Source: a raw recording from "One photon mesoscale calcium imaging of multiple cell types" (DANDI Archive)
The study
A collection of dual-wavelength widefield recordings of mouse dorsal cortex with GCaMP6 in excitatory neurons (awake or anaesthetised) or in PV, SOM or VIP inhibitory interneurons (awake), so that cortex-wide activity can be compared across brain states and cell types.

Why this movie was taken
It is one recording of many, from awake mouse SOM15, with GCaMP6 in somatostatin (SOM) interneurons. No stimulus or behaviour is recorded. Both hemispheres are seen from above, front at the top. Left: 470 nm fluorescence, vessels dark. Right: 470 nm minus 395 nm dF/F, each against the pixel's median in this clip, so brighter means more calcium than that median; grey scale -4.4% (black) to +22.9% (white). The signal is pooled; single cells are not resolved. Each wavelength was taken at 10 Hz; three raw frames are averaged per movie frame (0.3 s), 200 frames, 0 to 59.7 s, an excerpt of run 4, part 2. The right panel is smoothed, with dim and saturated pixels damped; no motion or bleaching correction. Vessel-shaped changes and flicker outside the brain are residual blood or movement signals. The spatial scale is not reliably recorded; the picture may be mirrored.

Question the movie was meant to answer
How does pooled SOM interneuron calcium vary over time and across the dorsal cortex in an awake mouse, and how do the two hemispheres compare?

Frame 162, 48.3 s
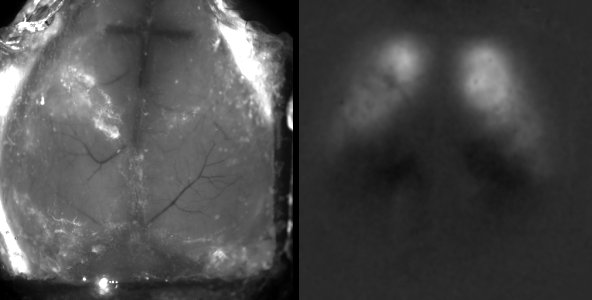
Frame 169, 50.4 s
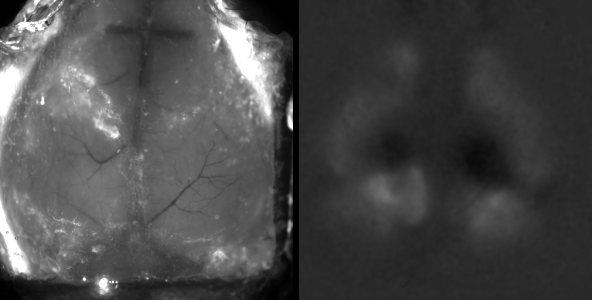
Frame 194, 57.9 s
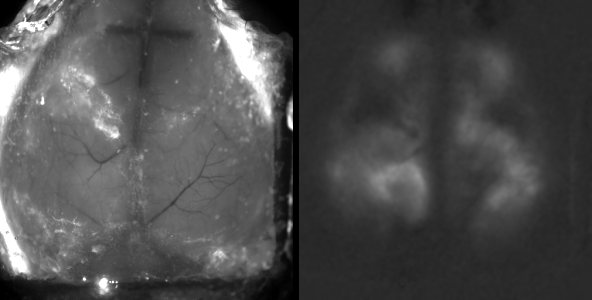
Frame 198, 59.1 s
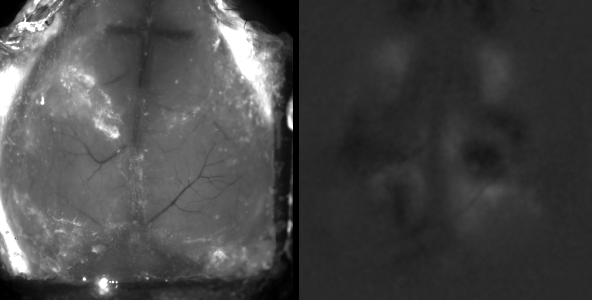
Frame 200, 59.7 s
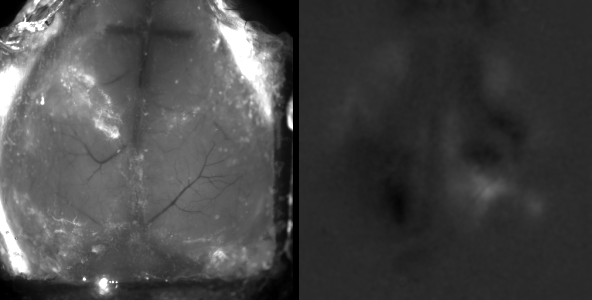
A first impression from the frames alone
A one-sided horseshoe of SOM activity recurs with almost the same outline. Seen: parts of a horseshoe appear at 49.2 and 50.4 s. A closely matching arc with a sharp medial limb, an anterior bend and a hollow open toward the back appears at 54.3, 56.1 and 57.9 s. No mirror-image arc appears opposite at 54.3 or 56.1 s. Knowledge: mouse higher visual areas form an arc around the front and inner side of primary visual cortex, and SOM cells are strongly driven by local and horizontal pyramidal axons. Inference: the arc could be a set of higher visual or parietal areas recruited together while the enclosed area is left out, without the callosal partner joining. A fixed circuit would explain the repeated outline better than a travelling wave. The blood-volume reference dims here after 54.0 s and again, more strongly, by 57.9 s, so 57.9 s is weaker evidence.

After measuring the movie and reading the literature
One-sided arc of inhibitory-cell activity recurs in place
In one awake mouse, a horseshoe-shaped patch of inhibitory-cell calcium lit up four times in about 14 seconds at the back of one hemisphere, two of them with a closely matching outline, but such repetition of local patterns proved common across these recordings.

Some needed tests cannot be run here: retinotopy, eye or body video, LFP and the rest of the run. One test that could be run came out against the finding's importance. Local patterns recurring at r > 0.88 are ordinary: they occur in 23 of 24 other windows of this movie and in 11-28 of 30 windows in each of five others.

The horseshoe itself is real. In posteromedial cortex of one hemisphere, pooled SOM calcium rises along a medial limb, an anterior bend and a lateral stub around a small hollow. There are four activations in about 14 s. Against the 56 s template, the 54 s event matches at r 0.88-0.94 and those at 45 and 49 s at best 0.67 and 0.66; nothing in the first 42 s exceeds 0.22. With pre-event frames subtracted, the tested pairs fall to 0.70-0.81, so the outline is similar rather than identical.

It is not blood or a baseline effect. The arc is in estimated 470 nm alone and in raw counts, under four baselines; the 395 nm pattern is weaker and opposite. In the 49 s event, however, the hollow is negligible. No same-time mirror arc was found even with midline shift and tilt (best 0.61, at the edge of the search), though the other side has its own activity at 50 and 58 s.

The enclosed area is not left out. It usually lags, joins, and in the 49 s event fills. It is also the strongest flickering spot in the cortex at 470 nm, nearly three times its mirror site, with no such difference at 395 nm. An active core with an intermittently recruited rim is the better description. A fixed territory is favoured: one map explains most variance in two events, onset order varies, and the medial edge matches a dark disc 45 s earlier. The 54 s event fits one map less well, and spread faster than 0.3 s would be hidden by averaging.

Maps place AM, PM and medial visual strips in this region, and one-sided visual responses are the known exception to bilateral activity, the nearest published result. Lateralised input is therefore plausible but untested. Local abnormality is the main rival: the core is one-sided, in one of six mice, and brighter at baseline than its mirror site, although the arc is smaller than the movie's bilateral events, unlike published aberrant events. SOM wiring and callosal non-participation were not tested.

What is left as new is a rim-and-core shape in SOM cells of one mouse, of modest interest.

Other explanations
(1) Locally abnormal or hyperactive tissue on one side. Seen for: one-sided fast core in 1 of 6 mice; scar-like bright tissue further forward in that hemisphere. Against: core baseline brightness near the limbs (20,900 against 19,400-20,200 raw units), though above the mirror site (17,600), which is for it; arc (6-9%) smaller than bilateral events (10-20%), unlike published aberrant events. Needs LFP. About 0.25.

(2) Travelling wave. For: in B anterior and lateral half-rise at 53.5 s, medial 53.7 s, core and posterior 53.75-53.8 s, and B has a second component. Against: medial first in C (56.1 s), core first in A at 470 nm (48.8 s) though not in the corrected signal; differences are about one 0.3 s frame. About 0.15; sub-frame spread untestable here.

(3) Blood volume, subtraction or baseline artefact. Against: arc in 470 alone and raw counts, under four baselines (r 0.91-0.94). For: 395 dims at the core by 2-4.5% and exaggerates the hollow at 57-59 s; the event A hollow depends on it. About 0.05 for the arc as a whole.

(4) Vessel, motion or window artefact: no vessel follows the medial limb or hollow; one crosses the outer anterior edge. About 0.03.
(Rivals overlap with the fixed-territory reading and do not sum to one.)

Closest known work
Nearest: PMC6510533 (opened, passages). Ongoing activity is largely bilateral, less so in monocular V1, and visual responses are unilateral. Same: one-sided posterior activity is an expected exception. Differs: excitatory GCaMP or voltage signals; most bilateral near the midline, so a one-sided medial limb is somewhat unusual. Left as new: a rim-and-core shape in SOM cells, one mouse.

PMC5218535 (opened, passages): retinotopic maps put AM, PM, MMA, MMP and a retrosplenial extension medial and anterior to V1. Same: candidate areas. Differs: stimulus-driven, not spontaneous SOM activity.

PMC5550430 (opened, passages): drug-induced focal V1 events start as standing waves in V1 and homotopic higher areas. Same: fixed map over focus and higher areas. Differs: induced, very large; here the core usually lags.

PMC5604087 (opened, passages): aberrant events in GCaMP6 lines; pathology criterion.

PMC10764905 (opened, passages): same imaging scheme, network-level, excitatory.

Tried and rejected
Rejected as cause of the arc: blood volume, vessel loop, choice of baseline (median, 10th percentile, last 24 s, raw counts: r 0.91-0.94), duplicated frames (0 in 6 movies).
Not found: a consistent wave order; a same-time mirror arc under midline shift and tilt; a mirrored arc at other times (best 0.73); a convincing arc in 5 other movies; a core lead over the limbs; a sharp rhythm in the core (largest peak 12% of power).
Came out against the finding: recurrence at r > 0.88 is ordinary; pre-event-subtracted B-C only 0.75; the hollow fills.

COULD PROCESSING MAKE IT? Averaging three raw frames hides order below 0.3 s and could make a fast wave look like a standing pattern. The 1.5 px smoothing is far smaller than the limbs (10 px or wider). Subtraction of 395 nm is excluded by the 470 signal; the median baseline by a check. Black-level clipping at -4.4% truncates the core's lows in quiet periods. The 60 s excerpt limits the count: all four activations fall in its last 15 s. The 470 and 395 estimates come from an 8-bit panel (about 158 raw units per level) averaged over ROIs, not from original data. Event window and ROIs were chosen by eye, and the core as a maximum, which favours it.

